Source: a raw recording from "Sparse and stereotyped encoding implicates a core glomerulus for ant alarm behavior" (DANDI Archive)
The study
The authors image calcium in the antennal lobe, the brain's first smell centre, of living clonal raider ants (Ooceraea biroi) given alarm pheromones, general odorants or paraffin oil (negative control). They ask how alarm pheromones are represented across glomeruli and how alike this is between individuals.

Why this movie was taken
It is one of many recordings in the unilateral alarm pheromone set, not chosen for what it shows. A clonal line B worker, 98-104 days into adulthood (ObirOrco-QF2, 15xQUAS-GCaMP6s, ie1-DsRed), received 12% 6-methyl-5-hepten-2-one from 2.3 to 7.3 s. GCaMP6s in olfactory sensory neuron axons brightens as calcium rises. Right antennal lobe by two-photon: up lateral, right anterior, though the picture may be rotated or mirrored. Left panel: fluorescence, dim planes brightened. Right panel: largest rise (dF/F) among planes over the first two volumes, black 0% or less to white +189%; falls are not shown, and movement or depth drift can cause speckle, patches or bright edges. Each frame is a maximum projection of 8 of 33 planes (35-140 µm deep, 15 µm apart), so depth is lost. 40 frames, about 1.2 s apart, 0-47.18 s; 0.385 µm per pixel. Sideways shifts were cancelled; bleaching was not corrected.

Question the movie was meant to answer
Does calcium in the antennal lobe change around this odour stimulus, and if so where, when and for how long?

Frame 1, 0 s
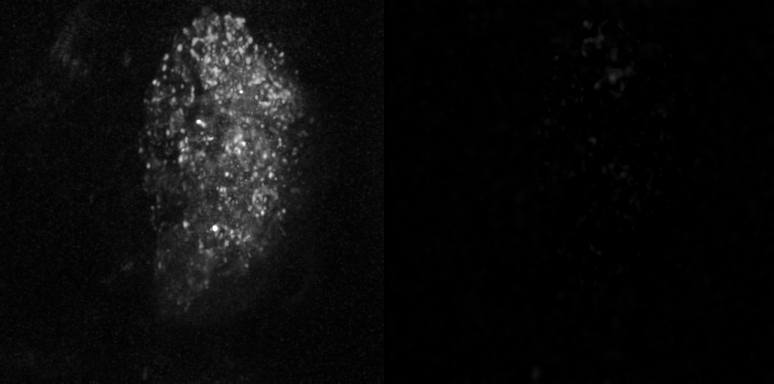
The antennal lobe is at rest, about 2.3 s before odour reaches the ant. Its input comes from olfactory sensory neurons in the antenna, whose receptors pair with Orco to form odour-gated cation channels. In insects generally, neurons sharing a receptor converge on the same glomerulus, where they synapse onto projection neurons and local interneurons; clonal raider ants have roughly 500 glomeruli (PMC11265976). Because the Orco driver puts GCaMP6s in the sensory neurons, the movie reports calcium in their axons and terminals, the input to the lobe, and not the output of projection neurons.

Resting GCaMP6s fluorescence already outlines the lobe as an elongated mass of beads and small loops, probably axon bundles and terminals around and within glomeruli. Brightness here reflects indicator amount and depth as well as resting calcium, so bright spots need not be active axons. The change map is almost black, with a few faint patches mostly toward the lobe's presumed lateral end. These are probably noise, slight movement or small spontaneous fluctuations; since this volume is half of its own baseline, little change is expected.

The test is whether 6-methyl-5-hepten-2-one recruits a few glomeruli or many, and how long their calcium stays raised. A small number of ant species use it as an alarm pheromone (PMC6153775), but the alarm compounds identified in the clonal raider ant itself are 4-methyl-3-heptanone and 4-methyl-3-heptanol (PMC9941220).

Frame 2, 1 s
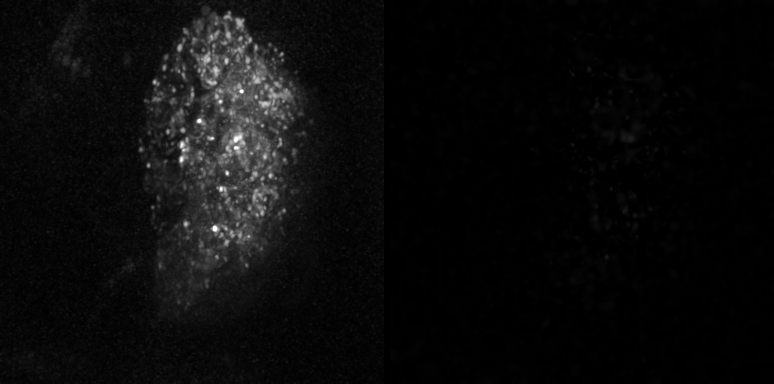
The sensory axons are still at rest, with no odour yet and no sign of a glomerulus switching on. The faint lateral patches seen at 0 s have gone, leaving only weak specks scattered nearer the middle of the lobe. That swap is partly built in: these two volumes are averaged to make the baseline, so tissue brighter in one must be dimmer in the other.

Some lateral loops have dimmed while a few beads deeper in the lobe and along one edge have brightened, each keeping its place among its neighbours. Slight movement of the brain in depth probably accounts for much of this, since it would bring different axon bundles into focus, though small spontaneous calcium changes in a few axons cannot be excluded. Two volumes set only a rough noise floor. An odour response should stand well above it, fill glomerulus-sized areas and last over successive volumes.

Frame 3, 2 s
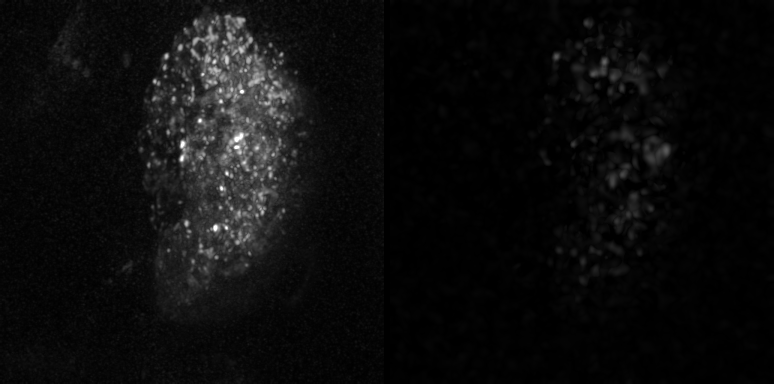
The sensory axons are probably not yet responding. This volume falls almost at nominal odour onset, around 2.4 s against 2.3 s, so little odour can have reached the receptors, yet weak rises appear at once from the lateral to the medial end, lifting the lobe's average from about 1% to 8%. Activity confined to axons of a few receptor types should not raise the whole lobe in one step. The resting pattern changes over the same interval, with lateral loops sharpening and medial tissue shifting in brightness, so the brain has probably moved in depth. This is also the first volume outside the baseline, so movement now shows up fully.

The best candidate for a real response is a ring-like cluster about 10 µm across near the lobe's presumed anterior edge, roughly the size of a glomerulus. If real, it would fit axons of one receptor type firing together and loading their terminals with calcium. Against this, some beads near the lateral end are just as bright, and in a recording of this ant given 4-methyl-3-heptanone the same region rises with the rest of the lobe at this very volume. A true response should strengthen in the same place in the next volumes.

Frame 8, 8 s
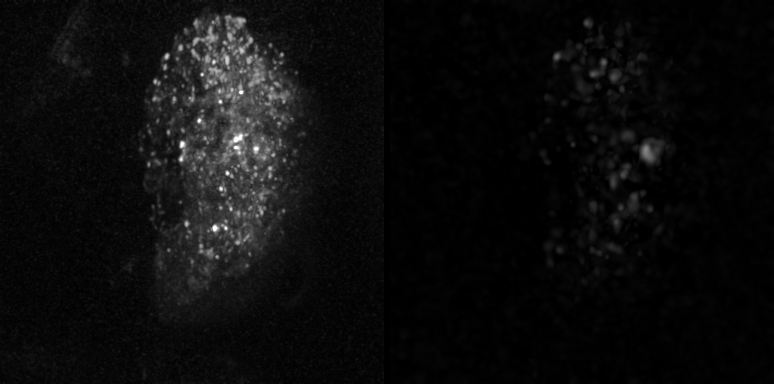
A small group of sensory axons now appears to be loading with calcium, late in the odour pulse and just past its end. The candidate near the presumed anterior edge stayed a weak ring from 2 to 6 s, then brightened at about 7 s and became a compact, filled spot at 8 s, with a matching new bright bead in the fluorescence. The ring at 2 s was therefore probably mostly movement, not response onset.

The spot's glomerulus-like size fits axons of one receptor type firing together, with calcium entering their terminals. GCaMP6s rises within hundreds of milliseconds, so it cannot explain a delay of about 5 s. Slow odour arrival probably can: in a related study from this laboratory, redirecting air through the odour vial took 3 s and the first five volumes were treated as free of responses (PMC11265976). A pure offset response is unlikely, because in a steadier repeat with this ant the same region starts rising during the pulse.

The scattered beads elsewhere hold steady or fade, as expected from a lasting depth shift since baseline. Only this spot clearly grows, which argues against drift of the whole brain as its cause. So far there is no sign of widespread recruitment.

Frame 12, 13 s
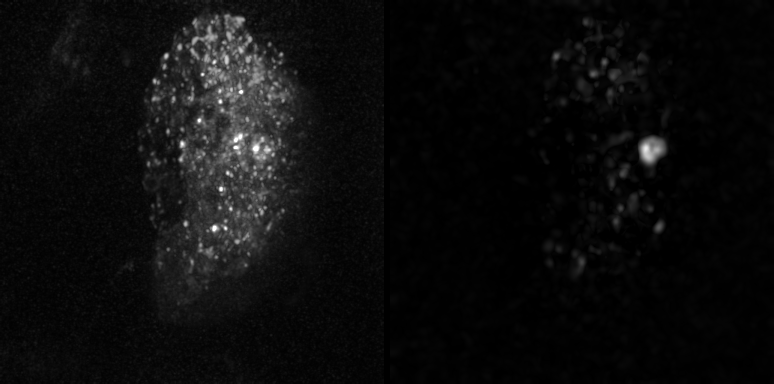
Axons feeding one glomerulus-sized region keep accumulating calcium well after the odour pulse nominally ended at 7.3 s. The spot near the presumed anterior edge strengthens in every volume from 8 to 13 s, more than doubling and filling into a rounded, lobed patch, while beads at the same place brighten in the fluorescence. It stays sharply bounded, as expected if one receptor type's terminals share a glomerulus.

GCaMP6s decays slowly, which could prolong a signal but not keep it climbing, so calcium entry probably continues. Odour arriving late, or lingering around the antenna or in its sensilla, could sustain firing.

A second, smaller group of axons is recruited about 30 µm farther medially along the same edge. It emerges at 8-10 s and reaches a rise of about 40-50% by 13 s, and a short rod brightens with it in the fluorescence while its neighbours do not. Only about 3-4 µm across, it may be an axon bundle or part of a glomerulus. Movement is an unlikely cause, because the same site also rises in this ant's other trials, including one with 4-methyl-3-heptanone. Most scattered beads hold or fade, so recruitment is sparse, and the main spot has not visibly peaked.

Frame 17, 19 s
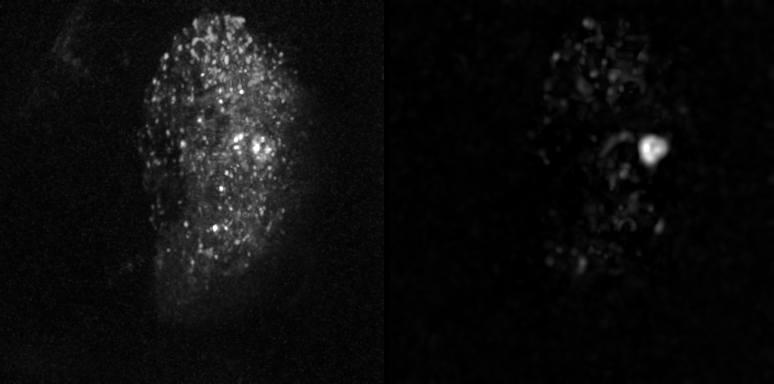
The axons supplying the main responding glomerulus-sized region are slowing toward a calcium plateau, about 10 s after the pulse nominally ended. Their signal climbs from 13 s to about 17 s, then changes little through 19 s, while its lobed outline stays fixed and the matching beads remain bright. GCaMP6s decay alone would let the signal sag, so calcium entry probably now roughly balances clearance, with these neurons still firing. Lingering odour remains the simplest explanation; prolonged receptor signalling would look alike. Chance activity is unlikely, because a repeat with the same odour in this ant loads the same region with a similar slow climb.

A faint arc curving from this region into the lobe is clearest at 18-19 s. It could be the incoming axon bundle or the rim of a neighbouring glomerulus, but it was already faintly present at 13 s and weakens at 16-17 s, so slight depth movement is at least as likely. The smaller medial site stopped rising at 13 s and holds its level, so its axons too are being kept loaded, at roughly a third of the main region's signal. No further site joins them for long, so activity remains sparse.

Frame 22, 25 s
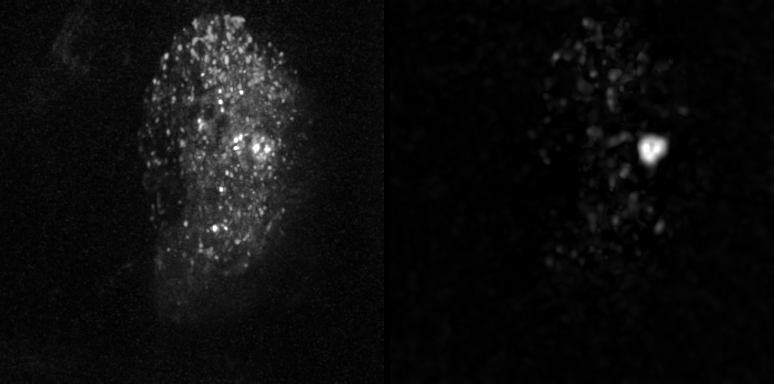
The axons supplying the main responding region load a little further before their calcium levels off, now about 18 s after the odour pulse nominally ended. Their signal steps up from about 120% at 19 s to 140% at 22 s, then stays between about 130% and 140% through 25 s, and its outline spreads only slightly. A single burst of firing should leave GCaMP6s fading over a few seconds at most, so this supports continued calcium entry, probably from sustained firing. Part of the region is near the top of the change scale, however, so further rises there could be hidden.

Two or three brighter cores persist inside the patch, matching beads in the fluorescence. They are probably dense terminals or axon bundles of one glomerulus, though adjoining glomeruli merged by the depth projection could look similar.

The arc beside it only flickers, strongest at 23 s and weaker a volume later, without following the patch, so it is not clearly the active incoming bundle. The smaller medial site holds its raised calcium. A faint diffuse spot farther into the lobe appears at 25 s, too new to judge, so recruitment remains sparse.

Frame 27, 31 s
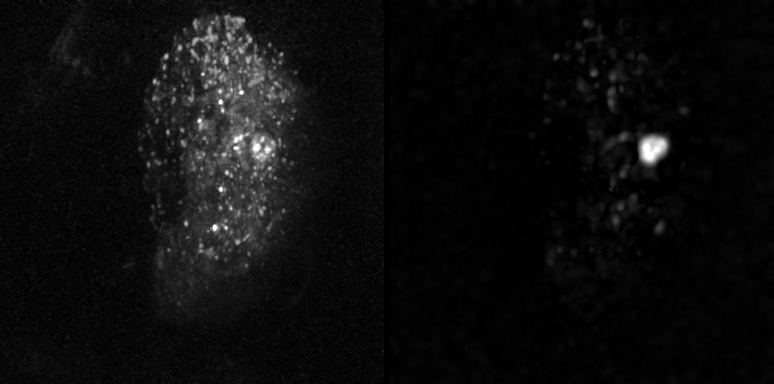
The axons supplying the main responding region are still loaded with calcium about 24 s after the pulse nominally ended, and their signal may even be creeping up. From 25 to 31 s the separate cores in the patch broaden and partly merge as the dimmer terminals between them fill in, while the outer boundary barely moves. The gain is small and near the top of the scale, so it shows persistence more firmly than renewed growth. In the fluorescence, the matching beads form a tight, roughly ring-shaped cluster, which favours terminals of one glomerulus over several merged in depth.

Many scattered beads fade slightly by 31 s, probably from movement or bleaching. Because the patch and the smaller medial site do not fade with them, their calcium is probably being actively sustained.

The arc beside the patch is continuous again from 27 s, so it is a real structure, perhaps an axon bundle or glomerular rim, but its changes do not follow the patch. Beyond its inner end, a diffuse spot about 6 µm across brightens within two volumes from 25 s, peaks at 27-28 s and has largely faded by 30 s. The fluorescence rises there too, so a few axons probably fired briefly, without the lasting load of the responding sites.

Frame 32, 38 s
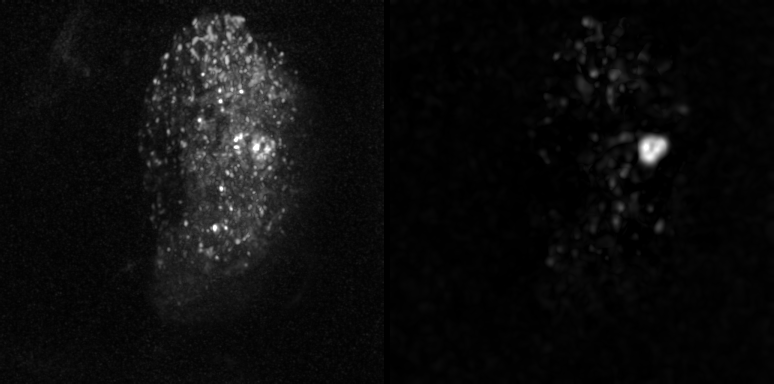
The axons supplying the main responding region still hold raised calcium about 30 s after the odour pulse nominally ended, and the plateau has stopped rising. The patch keeps the same lobed outline, while its interior dims slightly at 34 s, recovers by 36 s and separates again into distinct cores at 38 s. That flicker shows no clear direction, so the possible upward creep noted at 31 s was probably part of it. The slightly dimmer state at 38 s could begin a decline, but one volume cannot show that.

Such persistence far outlasts GCaMP6s decay after brief firing, so these neurons probably still fire or otherwise keep admitting calcium. Lingering odour or prolonged receptor signalling would look alike here.

The smaller medial site still holds about the level it had at 31 s, so its axons share this persistence. The neighbouring arc is weaker by 38 s, and other beads flicker without forming a new glomerulus-sized response. Sustained activity therefore remains confined to one main region and this small second site.

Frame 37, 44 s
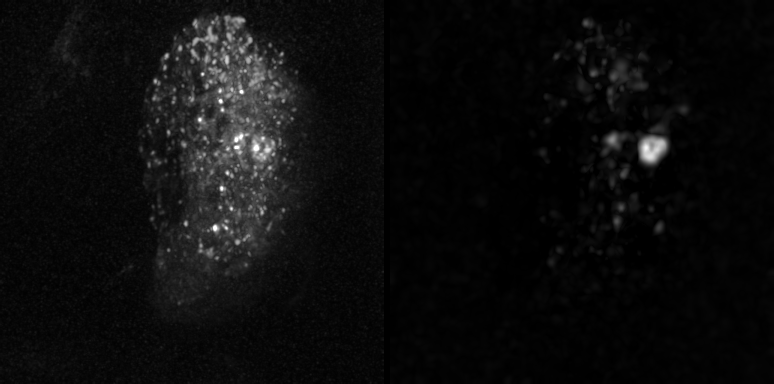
The axons supplying the main responding region begin to lose calcium, about 36 s after the odour pulse nominally ended. The patch keeps its lobed outline, but its signal falls from about 135% at 39 s to 116% at 44 s, below every level in the earlier flicker of the plateau. Clearance is probably starting to outpace calcium entry, though recovery is very slow. The smaller medial site weakens over the same seconds, which fits a shared odour drive fading.

The new change is beside the patch: the arc almost vanishes by 41 s, then its inner end brightens diffusely at 42 s and condenses into a small spot, reaching about 80% at 44 s. The fluorescence brightens there too. It lies about 9 µm from the spot seen at 27-28 s, so it is a different place. So abrupt a rise fits a brief burst of firing in a few axons, perhaps of a neighbouring glomerulus, with no fixed relation to the odour.

A faint strip from the patch toward the lobe's edge also strengthens from 41 s, a volume before the spot, so slight depth movement may add to the picture. The patch is dimming meanwhile, so activity is not simply spreading from it.

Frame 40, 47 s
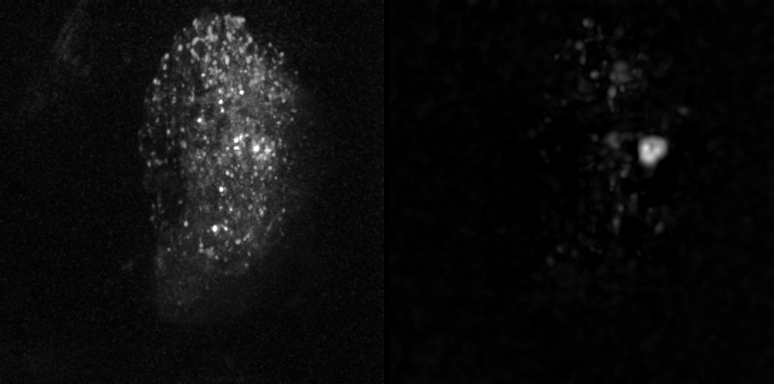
The axons supplying the main responding region still hold high calcium as the recording ends, about 40 s after the odour pulse, but they are clearly losing it. Their patch keeps its outline and cores while its signal falls to about 100% at 47 s, down by roughly a quarter since 39 s. Fluorescence elsewhere in the lobe drops only about 1% over these seconds, so bleaching is too small to explain it. The smaller medial site declines too, which fits calcium entry waning at both, though no return to baseline is seen.

The spot at the arc's inner end decays over about 4 s to half its peak, while the strip toward the lobe's edge is gone. An abrupt rise with a slower decay is what a brief burst of firing would leave in GCaMP6s, and spots of this kind arise at other places and times in this ant's repeat. A spontaneous burst in a few axons is therefore likelier than movement.

Calcium rose lastingly in one glomerulus-sized region, from about 7-8 s to a plateau near 22 s, and more weakly at one small medial site. The same main region responds in this ant's repeat with this odour but not with dilute 4-methyl-3-heptanone, so the odour very probably caused it. Such sparse input fits narrowly tuned receptors; a paraffin oil trial would complete the test.

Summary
Odour receptors paired with Orco depolarise sensory neurons in the antenna, and firing carries calcium into their axon terminals in the antennal lobe. GCaMP6s here reports that input, not the lobe's output. At 0-1 s the axons were at rest, with only faint scattered changes. A weak lobe-wide step at 2 s, including a ring near the presumed anterior edge, was probably mostly movement. From about 7-8 s, around the end of the odour pulse, the same place became a compact spot. Its calcium climbed until about 22 s, while its outline filled into a sharply bounded, lobed patch about 11 µm across, the size of a glomerulus. It held a plateau near 140% until about 39 s, then fell to about 100% at 47 s. A second site, only 3-4 µm across and about 30 µm farther medially, rose from 8-10 s to about 45% by 13 s, held, and weakened from about 42 s. Continued calcium entry, probably from sustained firing, best explains the plateaus, because GCaMP6s decay alone is too fast. Scattered beads changed weakly, probably through slight depth movement, while two small spots, at 25-29 s and 42-47 s, probably reflect brief bursts in other axons.

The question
Yes. Calcium clearly rises in one glomerulus-sized region near the presumed anterior edge and, more weakly, at one small medial site. The main rise is detectable from 7-8 s, slows near 17 s, plateaus near 22 s and is declining but still high at 47 s. The frames at 8, 13, 22, 38 and 47 s show this best, against rest at 0 s. The odour very probably caused it: a repeat in this ant shows the same region with the same slow time course, two other ants each show one strong, lasting region, and this ant given dilute 4-methyl-3-heptanone shows no comparable rise there. Sparse input matches what is known for alarm pheromones in this species (PMC11265976). What remains unclear is the timing. The rise begins about 5 s after nominal onset, and it is not stated whether the nominal times include the 3 s delay reported for this laboratory's olfactometer (PMC11265976). No paraffin oil trial was compared, the baseline is only two volumes, and falls are hidden, so weak or inhibitory responses could be missed.

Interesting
1. The sensory terminals load slowly and stay loaded about 40 s after the pulse, in both of this ant's trials with this odour. Lingering odour or prolonged receptor signalling could explain this. The persistence is clear, its cause is not. Measuring odour at the antenna with a photoionisation detector, recording from sensilla, and longer recordings would separate these.

2. The patch fills unevenly: the core on its inner side leads at 7-8 s, and the rest catches up by about 22 s. Axons of one receptor type may differ in sensitivity or timing, or two adjoining glomeruli may be merged by the projection. I am moderately sure of the pattern and unsure of its meaning. Finer depth sampling with single-plane fast imaging would test it.

3. The patch keeps its boundary while strongly active, with no lasting recruitment of its immediate neighbours. The small medial site also rises to 4-methyl-3-heptanone in this ant, so the two sites probably differ in tuning. This fits input segregated by receptor type, perhaps with lateral inhibition, though the latter is a guess. Imaging projection neurons, or blocking GABA receptors, would show whether the output is equally confined.

